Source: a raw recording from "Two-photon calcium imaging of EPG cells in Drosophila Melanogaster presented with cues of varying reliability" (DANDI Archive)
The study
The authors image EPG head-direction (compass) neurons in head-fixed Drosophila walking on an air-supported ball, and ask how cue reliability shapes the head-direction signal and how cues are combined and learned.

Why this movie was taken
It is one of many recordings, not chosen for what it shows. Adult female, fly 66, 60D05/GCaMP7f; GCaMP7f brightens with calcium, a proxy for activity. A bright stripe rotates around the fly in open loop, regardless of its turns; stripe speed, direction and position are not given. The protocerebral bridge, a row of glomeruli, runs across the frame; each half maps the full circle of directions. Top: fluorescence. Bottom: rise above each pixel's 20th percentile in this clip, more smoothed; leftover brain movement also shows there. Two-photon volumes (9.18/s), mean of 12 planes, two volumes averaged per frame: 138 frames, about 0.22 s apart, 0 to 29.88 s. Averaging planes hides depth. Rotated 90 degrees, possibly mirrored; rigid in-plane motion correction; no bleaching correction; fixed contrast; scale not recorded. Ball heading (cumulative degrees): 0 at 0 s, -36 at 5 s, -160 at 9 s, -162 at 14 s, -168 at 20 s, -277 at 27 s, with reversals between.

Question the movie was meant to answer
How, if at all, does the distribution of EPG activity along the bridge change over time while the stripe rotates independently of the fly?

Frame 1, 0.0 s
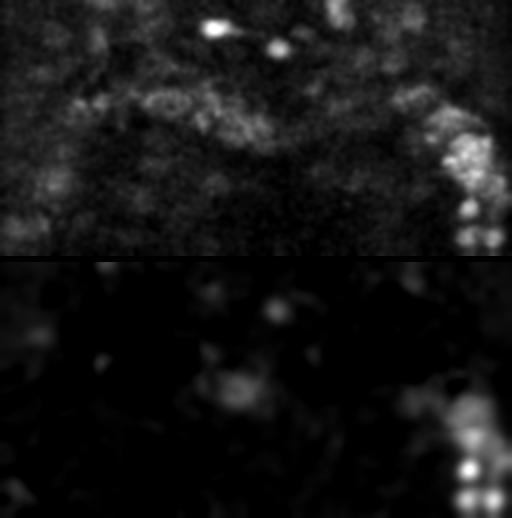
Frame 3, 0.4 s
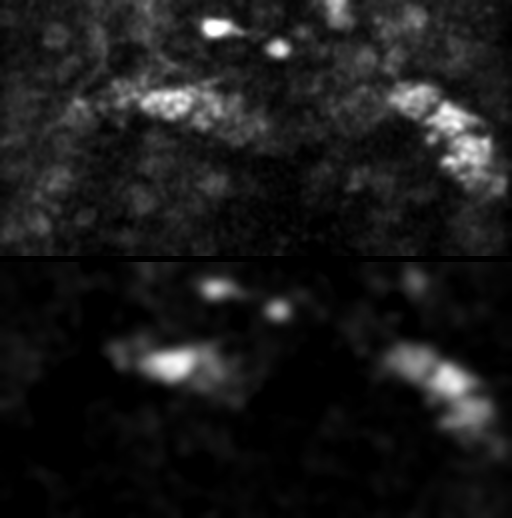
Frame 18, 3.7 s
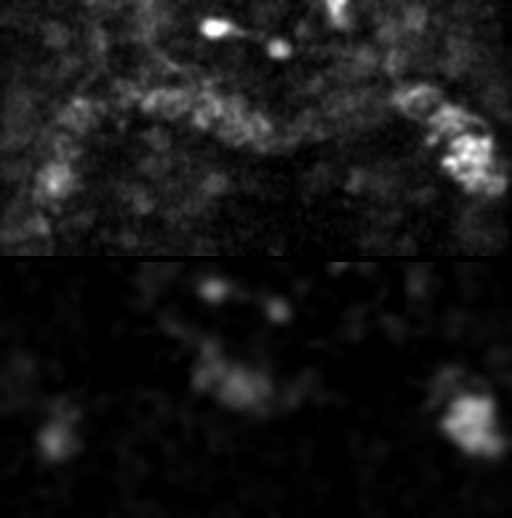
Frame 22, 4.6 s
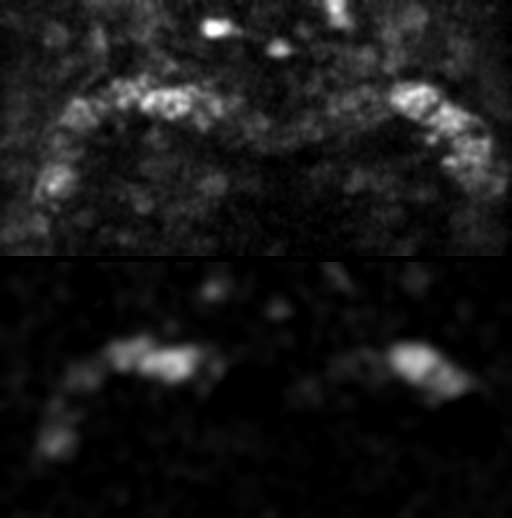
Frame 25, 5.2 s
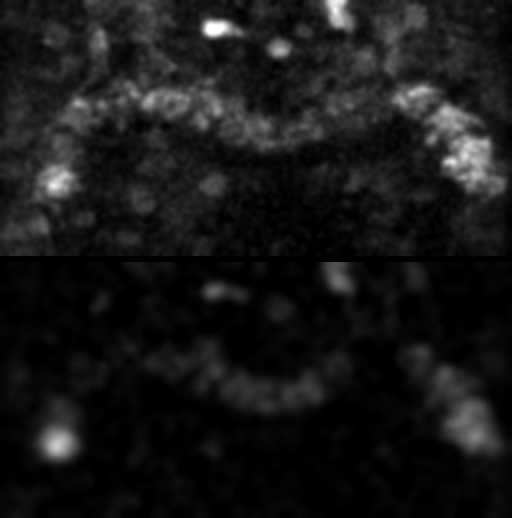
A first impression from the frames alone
Rocking stays in phase for about 15 cycles, and the pull toward mid-map reverses its rotational sense with the side the bump is on. Seen in frames, with times from the notes: mid-map stays, or leans toward mid-map, fall near 0.8, 2.6, 4.8, 6.5, (8.5), 10.3, 12.4, 14.4, 16.1, 18.1, 20.1, 22.2, 23.8, 25.7, 27.9 and 29.6 s. That is about 15 intervals averaging 1.9 s, with jitter of a few tenths of a second and no obvious phase slip. At 8.5 s the bump only crosses the seam toward mid-map. Seam-ward excursions fall roughly half a cycle between. The notes treat the hold (about 9 to 15.5 s) and the later alternation as separate episodes, but they share one phase. From 9 to 16 s the mid-map-ward pull moves activity outward in the right-hand half; from 18 to 30 s it moves activity inward. Inference: at a given phase the drive targets a fixed heading rather than imposing a fixed rotation. This is expected if a circulating stripe keeps a stable offset to the EPG map, with mid-map and seam about half a stripe cycle apart, and only partly pulls the bump. A turn-driven oscillation would not readily keep such phase, least of all from 11 to 14 s with a nearly still ball.

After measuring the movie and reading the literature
Compass bump is tugged once per stripe turn
In one clip of a fly watching a circling stripe, the brain's compass signal was tugged toward the same part of its map about every 1.9 seconds, in 14 of 15 cycles, with timing that shifted partway through; the cause is inferred because the stripe's position was not in the file.

The deciding tests could not be run: the stripe's angle is not in the file, ball heading is given once per second, and there is no dark recording of this fly. Cause is therefore inferred.

What is seen: the bump does not steadily circle with a stripe; it is nudged. I unrolled the bridge and decoded bump position; both halves agree (coherence 0.98). It leans toward mid-map in 14 of 15 cycles of 1.94 s, 4 of 5 on one side of the map and 10 of 10 on the other. At the same phase it moves in opposite directions on the two sides (difference -154 +- 20 deg). These are one fact: a lean that keeps its phase on both sides must reverse rotational sense.

What sets the rhythm: three other open-loop movies, from this fly and two more, have it at 0.525-0.530 Hz, in 15 of 15 cycles each. A fourth has 0.177 Hz, one third as fast. The closed-loop movie has no such peak (17 of 31 cycles). The Methods list 60 and 180 deg/s. The rhythm is thus very probably the stripe's turn, though 180 deg/s in this clip is inferred. Rocking rather than mostly following is clear only in this fly.

What went against the finding: timed by the other movies' stripe rate, only 13 of 15 cycles fit, and the phase steps by about 70 deg near the bump's jump at 8.3 s (p 0.0025). The 'stable offset' and 'no phase slip' parts are therefore not confirmed. An extra lean at 26.9 s, half a cycle off, was missed. A fixed-target pull explains velocity better over the whole clip (R2 0.19 vs 0.08), but not significantly, and worse within each epoch. Some surrogate tests reach only p 0.06.

Turning is not excluded as the reader thought: it may itself be timed by the stripe. Ball speed has excess power near the aliased rate in the same fly's other movie (p 0.015) but not significantly here (p 0.09). The nearly still ball at 11-14 s and the reversal argue against it as the main cause. An added visual response, or a once-per-cycle push along one axis, also remains; too few mid-transit frames separate a moving bump from a cross-fade. Averaging and projection are unlikely to have made the rhythm.

Known already: PMC9729112 reports that the EPG bump often failed to track a bar rotated in open loop accurately, at about 18 deg/s. The source paper plots open-loop responses at these speeds in Extended Data Fig. 7, which I could not see. What is left is a description, in one fly, of rocking with a near-constant phase and a possible offset step. Raw stripe angle and 50-Hz ball yaw would settle it.

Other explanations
1. Stripe-timed turning carries the bump (about 0.2). The reader's claim that turning would not keep such phase is unsound, since turning can follow the stripe. At 1 Hz sampling 0.526 Hz aliases to 0.474 Hz; ball speed has excess power there in the same fly's other movie (permutation p 0.015, about 19 deg), not significantly here (p 0.09, about 5.5 deg), nor in flies 63, 64, 68 (p 0.14, 0.35, 0.60). For it: bump-ball step correlation -0.31 here with one clock scaling, and -0.28 to -0.48 in flies 64 and 68. Against: 0.00 with the other scaling here, reversal with side, nearly still ball at 11-14 s.
2. Added visual response cross-fading with a resident bump (about 0.25). Mean bridge fluorescence also peaks at 0.519 Hz. Mid-transit vector strength is 0.80-0.96 of that at the extremes; pure cross-fade predicts 0.66-0.91. This leans toward translation but on 3-6 mid-transit frames per epoch, so undecided.
3. Once-per-cycle push along a fixed axis, for example the stripe crossing the missing LED panel; not excluded in this clip. Overlaps with 2.
4. Brain motion, light leak, contrast (below 0.03): background lacks a matching sharp peak (0.49 Hz, ratio 3.9).
5. Chance (below 0.05), despite some surrogate tests at p 0.06, because the frequency matches other movies.

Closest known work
PMC9729112 (opened), nearest: EPG imaging with a bar rotated in open loop at about 18 deg/s. The bump rotated in sync with the cue but often did not track it accurately, 'probably because the imposed rotation of the cue conflicts with the fly's internal self-motion signals'. Same: partial visual control of the bump in open loop. Differs: a tenth of the inferred speed; passages read do not describe cycle-by-cycle rocking or sense depending on side. What is left as new: that description, in one fly.
PMC12321575 (source, opened): same experiment, open-loop responses in a figure not seen.
PMC5306390 (opened): ring-attractor model where the bump slides or jumps to a moving bar and follows it; no partial locking in passages read.
PMC9286743 (opened): model where visual input dominates bump position; no rocking in passages read.
PMC5440168 (opened): no 'open loop' match. PMC12724720 (opened): only closed loop matched.
Seelig and Jayaraman 2015 not available. That a weakly forced phase oscillator rocks rather than locks is theory from memory, not a citation.

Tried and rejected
Stripe direction from this clip: forward and backward attraction fit equally; rotary spectrum nearly balanced, 26.3 vs 23.4. Unwrapped-phase velocity as rhythm measure: peak at 1.75 s, probably disturbed by wrap jumps. Whole-clip model comparison as proof of fixed-target attraction: not significant. Bump-ball step correlation at 1 Hz: depends on clock scaling. Sense reversal in flies 63 and 64 (170-180 deg) is not counted, as circulating bumps tie side to stripe phase. Automatic band-pass peak picking: 17 peaks, 1.85 s, residual SD 0.55 s, because of the extra lean near 26.7 s. Translation against cross-fade: too few frames.
Processing checks: the clip is the whole file (volumes 1-276 of 276). A 1.9 s cycle spans about 9 averaged frames, so pair-averaging does not create it. I used the top panel, not the baseline-subtracted one, and the rhythm is visible without per-pixel scaling. Averaging 12 planes could hide depth motion, but this would not readily shift both halves together at the period found in other movies. Two-volume averaging can blur a fast jump into a cross-fade.

